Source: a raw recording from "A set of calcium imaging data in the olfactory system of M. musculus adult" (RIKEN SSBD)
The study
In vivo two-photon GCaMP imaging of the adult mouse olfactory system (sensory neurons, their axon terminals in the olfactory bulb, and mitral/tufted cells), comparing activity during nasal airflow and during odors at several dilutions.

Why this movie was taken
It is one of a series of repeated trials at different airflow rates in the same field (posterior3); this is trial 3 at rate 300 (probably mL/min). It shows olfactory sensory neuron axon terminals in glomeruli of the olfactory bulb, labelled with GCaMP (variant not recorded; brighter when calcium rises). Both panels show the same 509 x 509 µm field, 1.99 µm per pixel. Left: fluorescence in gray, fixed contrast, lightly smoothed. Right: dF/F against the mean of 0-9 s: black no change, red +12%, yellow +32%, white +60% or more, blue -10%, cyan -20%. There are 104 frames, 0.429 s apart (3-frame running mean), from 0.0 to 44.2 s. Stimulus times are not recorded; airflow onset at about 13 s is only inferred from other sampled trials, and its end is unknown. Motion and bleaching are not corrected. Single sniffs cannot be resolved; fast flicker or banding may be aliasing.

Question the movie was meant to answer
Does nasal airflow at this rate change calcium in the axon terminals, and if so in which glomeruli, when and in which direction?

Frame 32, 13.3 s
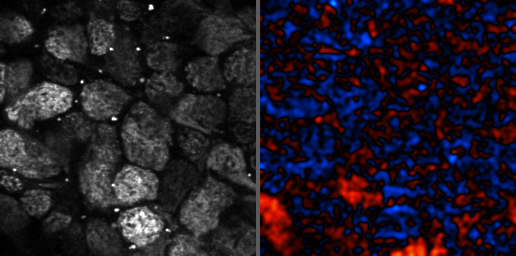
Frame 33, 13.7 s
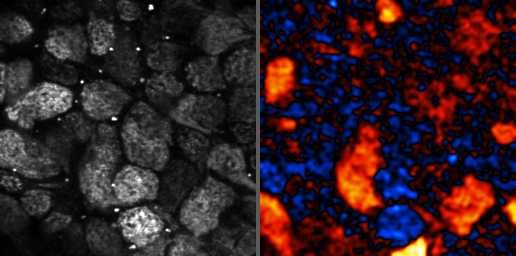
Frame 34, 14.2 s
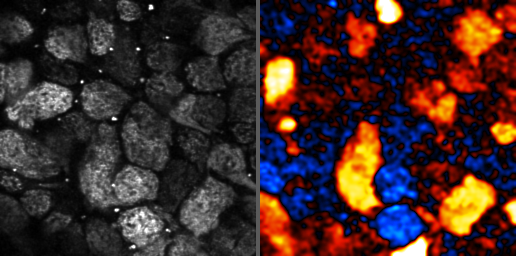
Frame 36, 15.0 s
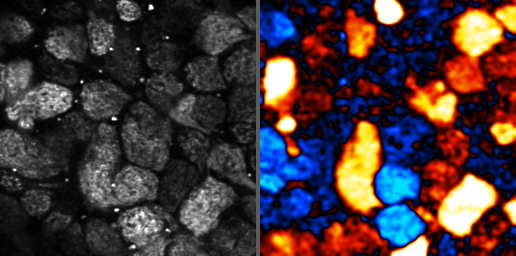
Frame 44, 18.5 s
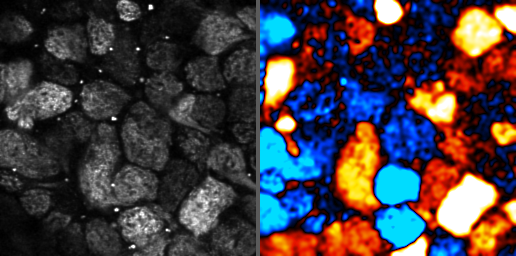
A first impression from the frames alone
One receptor channel switches from early excitation to deep, long suppression during continued probable airflow. Seen: it is among the first to rise (13.3 s), is raised at 13.7-14.2 s, falls to about baseline or below by 15.0 s, and passes the -20% limit by 18.5 s. It leaves that limit only near 36-37 s, while adjoining bottom-edge neuropil stays excited during airflow. Ordinary adaptation or indicator decay would return calcium toward rest, not well below it. Inference: a brief burst may be followed by loss of tonic firing (after-hyperpolarisation, or block after strong depolarisation) or by strong intraglomerular presynaptic inhibition. This makes it the best test case, because its own excitation precedes its suppression.

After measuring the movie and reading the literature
Strong airflow flips one smell channel from on to off
In one mouse, a cluster of smell-nerve endings brightened for about a second when strong airflow probably began and then fell far below its resting level in 4 of 4 recordings, but stayed above rest in the one recording at each of two weaker flows; why is unknown.

What cannot be tested here comes first: there are no spike or cell-body recordings, no drugs, no stimulus or breathing record and no trial order, and only one trial was opened at each weaker flow. So the cause of the effect below, and whether flow rate itself sets its direction, remain untested.

Sensory axons in one dim glomerulus, lower-left corner, show both a rise and a deep loss of calcium. In the main movie fluorescence rises at 13.3 s, peaks at +52% at 14.2 s, falls below rest by 15.0 s and sinks to about -65%. Other glomeruli suggest that airflow ends near 24 s, yet this one stays below -20% until about 42 s.

The reversal occurs in 4 of 4 rate-300 trials. In three, 403 to 479 of 480 pixels both rise and later fall; in trial 1 the rise is weak and only 169 do. In the single rate-100 and rate-50 trials the onset rise is present, but no pixel falls and the plateau stays above rest. A small left-edge territory, found afterwards, also reverses in 4 of 4 rate-300 trials; at weaker flow it is near or above rest, with later dips to -18%.

Drift and colour scaling do not explain this. Neighbour texture is intact when the reversal happens and degrades somewhat later, but equally at rate 100, where there is no suppression. Averaging three frames smears the burst but cannot invent an undershoot.

Resting brightness differs among rate-300 trials, yet all reach a similar floor, as if ongoing activity were switched off. I infer a peripheral loss of tonic firing. Slow recovery favours this in three trials, but in trial 4 the corner glomerulus (7.7 s) hardly differs from its slowest neighbour (7.7 s). Burst size also goes the wrong way for a simple after-effect of excitation: the largest bursts come with least suppression. Odor washout by fast air is therefore a close rival, and presynaptic inhibition is not excluded.

The nearest paper opened, PMC6768483, reports pressure-dependent sensory input and mild dorsal suppression, not this sequence in the passages read. The probable source, Iwata and colleagues 2017, could not be read and its Figure 1D may show this field. What remains is a repeatable, flow-associated sign change in one glomerulus, and probably a second, of one mouse.

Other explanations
1) Odor washout or inhibitory odorant in the air (about 28%): fast air removes an odor that supports tonic firing; the early rise is mechanical or a puff. For: greater loss at higher flow, slow recovery, loss unrelated to burst size. Against: nothing decisive; air composition unknown.

2) Presynaptic inhibition, GABA-B or D2 (about 13%): a known caveat; PMC7335155 describes GABA-B effects as largely intraglomerular gain control. Against: larger excitation at low flow brings no suppression below rest (2 of 2), and recovery is slow in 3 of 4. Interglomerular inhibition is not excluded.

3) State or trial order rather than rate (about 4%): baseline varies between trials (9.5-15.9), and 300_4, the lowest, has the shallowest loss. Against: the 100 and 50 baselines (11.6, 13.7) fall inside that range, yet neither shows suppression.

4) Overlap with another territory (about 3%): 300_1's weak, poorly matched rise could be mostly this. Against: 403-479 of 480 pixels both rise and fall in the other three trials.

5) Focus, motion, blood or bleaching (about 2%). In-plane drift is under 0.5 pixel. Neighbour texture correlation with baseline is 0.96-0.97 at f36, when reversal has already happened, but falls to 0.80-0.89 by f45-53 at rate 300, so a small focus change or dimming is possible later. It falls equally at rate 100 (0.79 at f53) without suppression of the corner glomerulus, so it does not explain the effect.

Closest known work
Nearest opened: PMC6768483. Same: OSN axon glomeruli at several air and vacuum flows; pressure-dependent responses; mild suppression in dorsal bulb. Left as possibly new: a brief rise followed by deep, long loss in the same glomerulus at strong flow, with sustained excitation at weaker flow.

PMC13116878 (opened): glomerular basal activity partly driven by airflow and OSN spiking, with graded decreases to odorants; no rate reversal in the passages read. PMC7335155 (opened): inhibitory odor responses and the GABA-B caveat; constant 100 mL/min. PMC12506969 (opened): airflow discrimination, interneurons. PMC3027679 (opened): flow rate changes mitral/tufted firing in rat. PMC6597857 (opened): clean-air suppression in mitral/tufted cells. PMC11521970 (opened): inhibition before excitation in electroolfactogram, the opposite order. PMC9354957 (opened): method. PMC9352350 (opened): nothing similar in the matching passages.

Only passages around search words were read. Not readable: Wu 2017 (PMC6596515), Iwata 2017, Inagaki 2020.

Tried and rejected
In-plane motion; overlap with the persistent strip; baseline level as cause of the sign; colour-map artefact (left panel shows the same).

Processing: the 3-frame mean (about 1.3 s) and light blur smear onset and may blunt the peak, but averaging cannot create a rise followed by a fall below baseline; unresolved sniffs could shape the brief peak. The display black level and detector offset affect percentages, so depth is approximate. Single-plane imaging, not a projection.

Inconclusive: bright puncta as a focus control were too noisy; automatic segmentation merged the corner glomerulus with its neighbour, so its count of reversing territories (0-2 of up to 38) is not usable as a frequency. Ten searches found no identical report.

